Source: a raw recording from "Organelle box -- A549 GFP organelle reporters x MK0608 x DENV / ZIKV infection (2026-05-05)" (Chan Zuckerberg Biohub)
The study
Live A549 human lung adenocarcinoma cells carry one GFP organelle marker (SEC61B, TOMM20 or G3BP1) and one mCherry virus reporter. Wells combine the replication inhibitor MK-0608 or its solvent DMSO with no infection, dengue (DENV) or Zika virus.

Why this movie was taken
It is one of 16 fields of well D2, uninfected with DMSO, a control condition; fields may overlap and are not independent replicates. Nobody chose it for what it shows. Top left: GFP-G3BP1, a stress granule marker (maximum projection, perhaps not the cells' whole depth). Top right: label-free phase, one plane. Bottom left: mCherry pAL40, a DENV infection sensor; from general knowledge, such sensors are anchored in the endoplasmic reticulum and move into the nucleus when cut by the viral protease. Bottom right: merge, GFP green, mCherry magenta. Only 4 frames, at 0, 6, 12 and 18 h after the first, so cells can move, divide or detach unseen between frames. Spinning-disk confocal, 0.353 µm per pixel. Fluorescence is reduced in size, at gamma 0.7 and fixed contrast; the brightest parts can saturate. Bleaching, drift and focus are uncorrected.

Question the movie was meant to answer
The record states none for this field. As a control: where are G3BP1 and the sensor in uninfected, vehicle-treated cells, and does either signal, or the cells' number or shape, change over 18 h?

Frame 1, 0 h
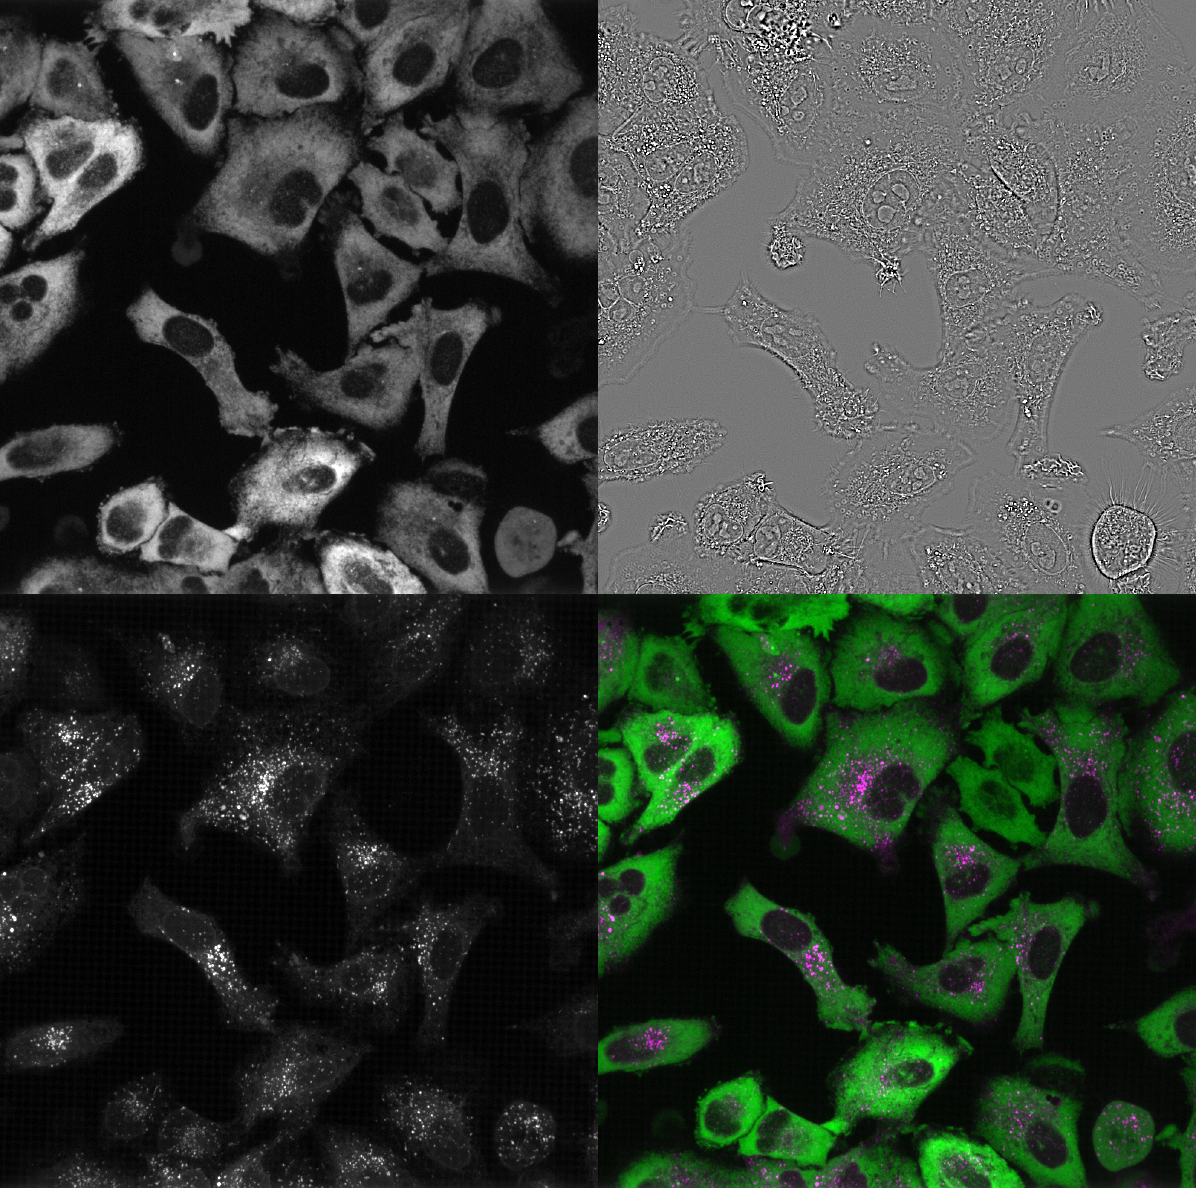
These A549 lung carcinoma cells are the uninfected, vehicle-treated baseline. G3BP1 is an RNA-binding protein that normally stays dispersed in the cytosol. When translation initiation stalls, mRNA released from polysomes lets it condense into stress granules. The sensor is presumably held at the ER until a dengue protease cuts it and frees its mCherry to enter the nucleus. Without virus, neither switch should be thrown, so the next 18 h test how stable both readouts are in growing cells.

For now the cells look largely unstressed. G3BP1 fills the cytoplasm smoothly and is mostly kept out of the nuclei; a few cells hold one or several small bright foci, too sparse to suggest a general stress response. Its level varies several-fold between neighbours, probably because of differing expression and cell thickness. The sensor has three pools: many puncta, often clustered beside the nucleus, a faint cytoplasmic haze, and a rim at the nuclear edge, as expected for protein in the nuclear envelope, which is continuous with the ER. The haze is not excluded from nuclei as G3BP1 is; over most of them it is about as bright as in nearby cytoplasm, so cleavage would have to show as a rise above this baseline. The puncta may be lysosomes, since mCherry keeps its fluorescence there (PMC3931630), though no marker here confirms it. Two adjoining G3BP1-positive cells show almost no sensor, so they could not report cleavage.

Most cells are spread, with open gaps to move into. One rounded cell, tethered by retraction fibres, has G3BP1 throughout and no nuclear void, as expected in mitosis after nuclear envelope breakdown.

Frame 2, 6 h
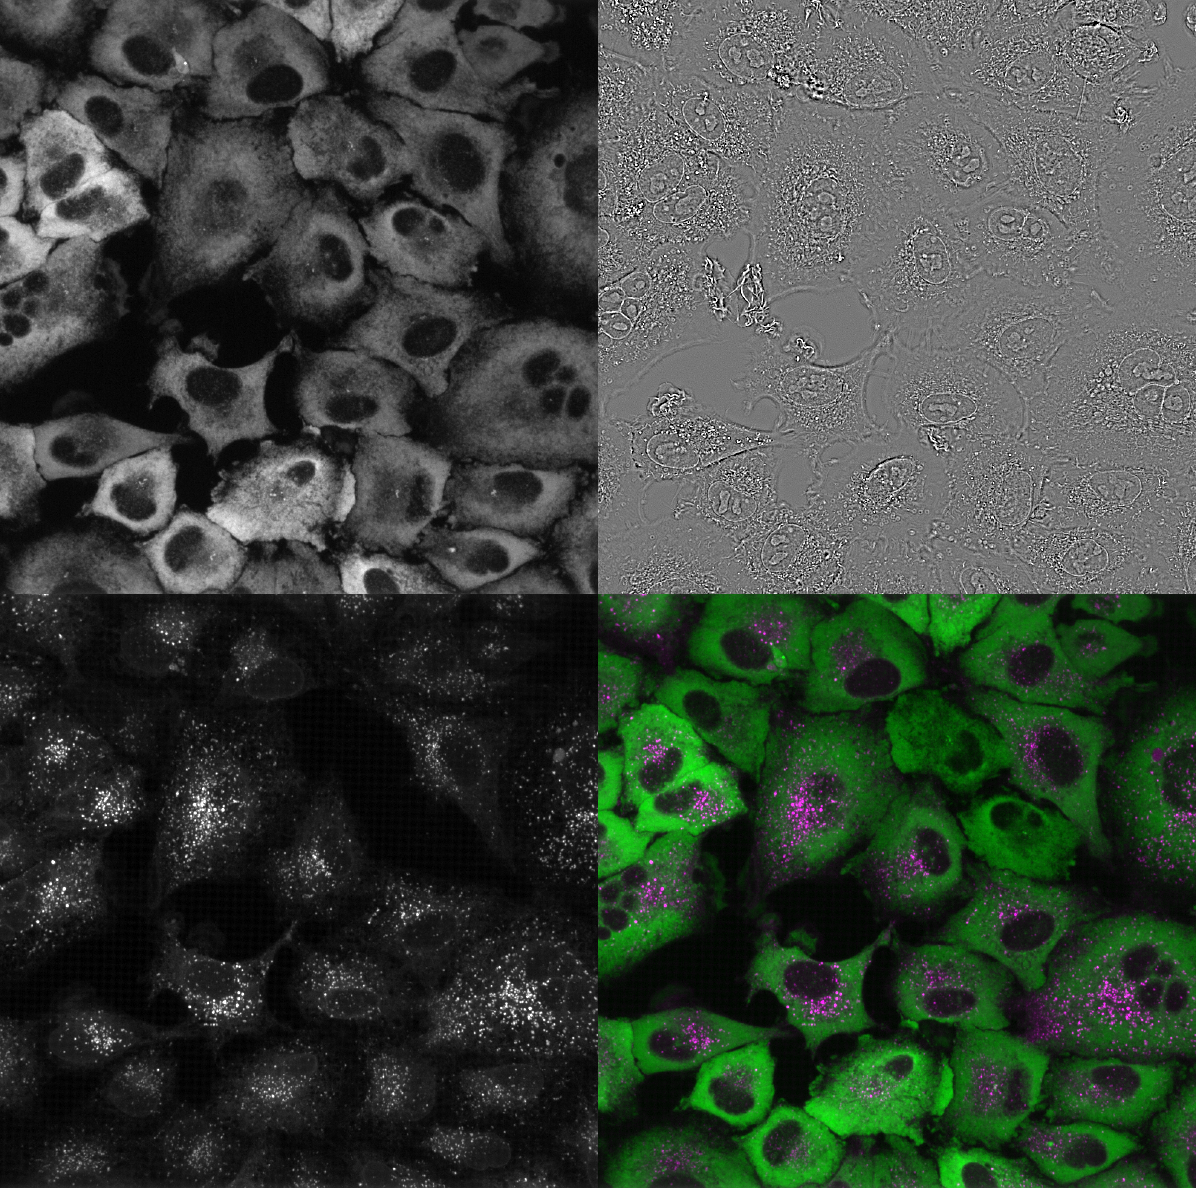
The uninfected cells are spreading into free space and closing up the monolayer, covering about 30% more of the field than at 0 h, with no sign of a stress or protease response. Several cells that were narrow or angular are now broader and meet their neighbours along longer borders. Beside a remaining gap, one cell has concave edges strung between pointed corners, as expected when actomyosin tension pulls between adhesion sites. A large cell with several nuclei has also come into view, probably by migration or spreading. The earlier rounded cell is gone and flattened cells occupy its area; that fits completed mitosis, but its daughters cannot be traced across 6 h.

G3BP1 remains smooth in the cytoplasm, with only isolated foci, so translation has probably not stalled broadly. The sensor stays mainly in perinuclear puncta. Its faint haze over the nuclei has not clearly risen relative to the cytoplasm, so nothing points to cleavage. The two sensor-poor cells, probably sisters, have apparently moved apart and spread while staying sensor-poor, which points to a lasting difference in expression rather than a brief fluctuation.

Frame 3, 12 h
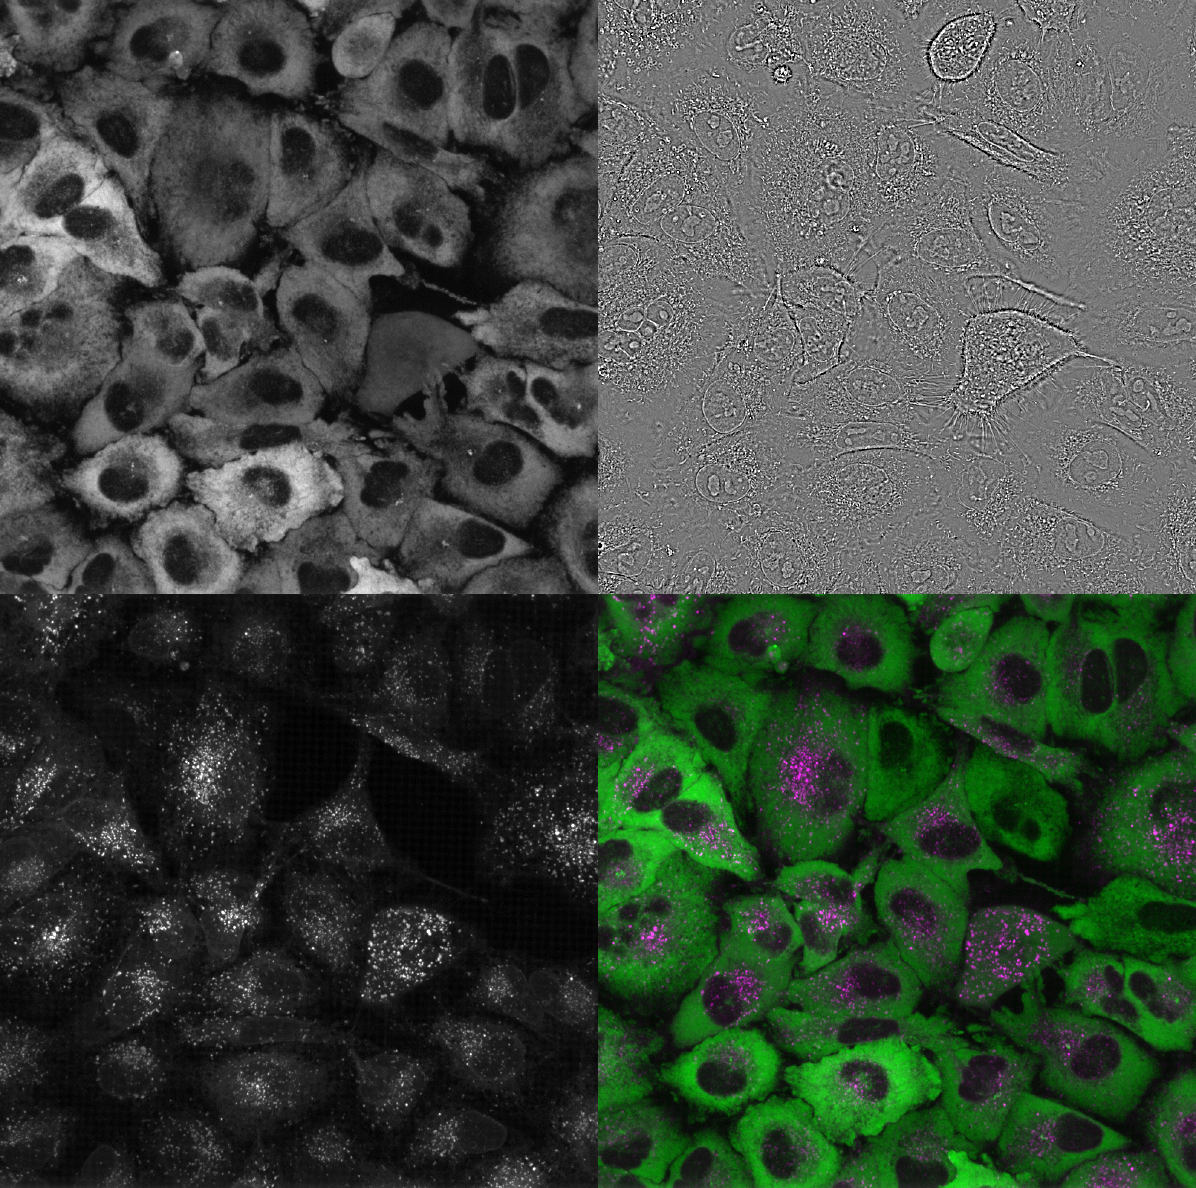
The uninfected cells keep moving and filling space, and two have probably entered mitosis. Beside the area that held the large multinucleated cell, and only partly overlapping it, a contracted cell now hangs on retraction fibres. Its large, strong sensor puncta suggest it is the same cell, displaced. The link is uncertain, because two adjoining cells with lobed nuclei now lie where the multinucleated cell's nuclei were; their sensor is far weaker, which makes them less likely heirs. G3BP1 runs through the contracted cell without nuclear voids, and its puncta have scattered rather than forming a central cluster, as expected when nuclear envelopes break down and the interphase microtubule array is rebuilt into a spindle. No chromosome marker confirms this, so early detachment remains possible, though its smooth G3BP1 argues against a stress granule response. A rounded, refractile cell also lacks a clear nuclear void. Neither is evidence of sensor cleavage, since no separate nucleus fills with mCherry.

Neighbours have moved into the central gap. A sensor-positive cell now wedges between the two sensor-poor cells; they are more clearly separated than at 6 h, when they still lay close. Another sensor-poor cell has appeared nearby. Elsewhere G3BP1 stays smooth with rare foci, and sensor puncta stay mostly outside nuclei.

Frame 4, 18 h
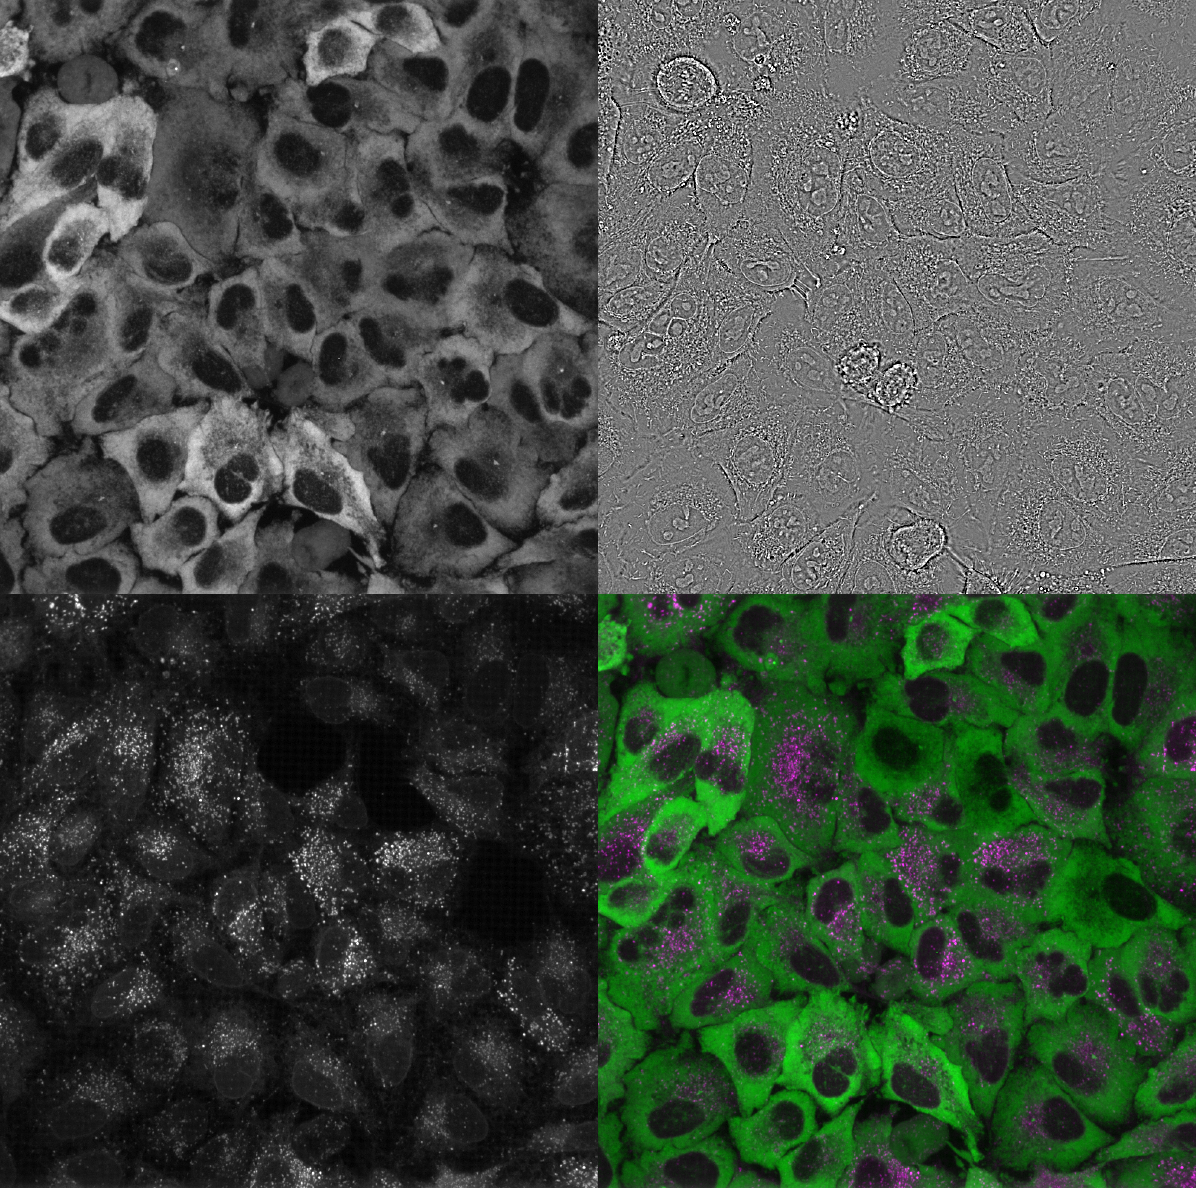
The uninfected cells are still proliferating and have nearly closed the monolayer, while both readouts stay in their resting state. The clearest evidence is a rounded cell in probable metaphase: a narrow bar about 7 µm long excludes G3BP1 at its centre and coincides with a band in phase, as expected for a chromosome plate seen edge-on. The contracted, puncta-rich cell from 12 h has given way to several flattened cells with strong sensor puncta and clear G3BP1-poor nuclei. That favours mitotic exit over detachment, though lineage is unproven. The other rounded cell has also gone, and two adjoining cells with similarly high G3BP1 lie nearby, plausibly its daughters. A close pair of rounded, rough-surfaced cells may be finishing division or dying; another rounded cell has retraction fibres. Their low G3BP1 may mean they rise beyond the imaged depth.

Crowded cells now meet along continuous borders. G3BP1 remains smooth with rare foci in the spread cells. One exception, cut off by the field's edge, is a bright, blebbed cell with coarse G3BP1, perhaps dying. Sensor puncta stay mostly outside nuclei, and the nuclear haze is no stronger relative to cytoplasm than before, even after the probable divisions. Three sensor-poor cells persist, supporting stable expression differences. Growth alone therefore triggers neither a general stress granule response nor apparent sensor cleavage here.

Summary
G3BP1 condenses with untranslated mRNA when translation initiation stalls. The sensor, presumably ER-anchored, releases mCherry to the nucleus when dengue protease cuts it. These uninfected A549 cells showed no general sign of either response while they spread, migrated and probably divided. At 0 h they formed loose groups with open gaps, smooth cytoplasmic G3BP1 and perinuclear sensor puncta. One rounded cell with no nuclear void was probably in mitosis. By 6 h cells had broadened and lengthened their contacts. At 12 h a contracted cell, perhaps the multinucleated one seen at 6 h, had G3BP1 throughout and scattered puncta, consistent with nuclear envelope breakdown. By 18 h flattened, puncta-rich cells with clear nuclear voids lay near its place, and a new rounded cell showed a probable metaphase plate. The monolayer was then nearly closed. Two adjoining cells lacked visible sensor at 0 and 6 h; three such cells were seen at 12 and 18 h.

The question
The movie answers this partly. In all four frames G3BP1 stays mainly cytoplasmic with small, sparse foci; their number rises only about as fast as the area the cells cover. The one clear exception is a blebbed cell at the field's edge with coarse G3BP1, perhaps dying. The sensor stays mostly in cytoplasmic puncta, with a nuclear rim and a faint haze. Over most nuclei the haze is about as bright as in nearby cytoplasm, whereas G3BP1 drops to about a fifth of its cytoplasmic level. This nuclear signal could be envelope above and below the nucleus, out-of-focus cytoplasm or a little free mCherry. Its ratio to cytoplasm shows no clear trend over 18 h, and another uninfected field of the well looks similar, so it is a baseline against which cleavage must be judged. Cell number rises from roughly 35 to 60 by eye, counting cells cut by the edges (0 versus 18 h), through probable division plus migration, and cells become more crowded and polygonal. Six-hour gaps could hide transient granules, and lineages cannot be proven. Display scaling and uncorrected bleaching leave small intensity changes open. Sensor-poor cells could not report cleavage.

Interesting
1. Much of the sensor sits in puncta rather than an obvious ER network, although the nuclear rim fits an ER-anchored pool. Lysosomal or autophagic turnover could leave durable mCherry there; mCherry is known to persist in lysosomes (PMC3931630). The pattern is clear, its identity uncertain. Test with LAMP1 or LysoTracker colocalisation, an ER marker, and blots for mCherry fragments.

2. Multinucleated or lobulated cells may differ in fate: one near the field's edge appears to persist for 18 h, while another may have contracted into mitosis by 12 h and given several cells. In other human cells, regressed cytokinesis leaves multinucleated cells with extra centrosomes and is linked to multipolar mitosis (PMC4891019). Confidence is low, since the contracted cell lies mostly beside the multinucleated cell's earlier place and two cells with lobed nuclei lie where its nuclei were; only its strong sensor puncta favour the link. Test with a histone reporter and imaging every 5–10 min.

3. A bright G3BP1-channel body recurs in nearly the same place at all four times, beside refractile debris and rounded mCherry-channel bodies, and looks like a ring at 18 h. That favours autofluorescent or engulfed debris, or a stable aggregate, over a stress granule. Recurrence is fairly clear, identity is not. Test with z-stacks, parental cells, poly(A) RNA or TIA1 staining, and cycloheximide, which should dissolve canonical granules.

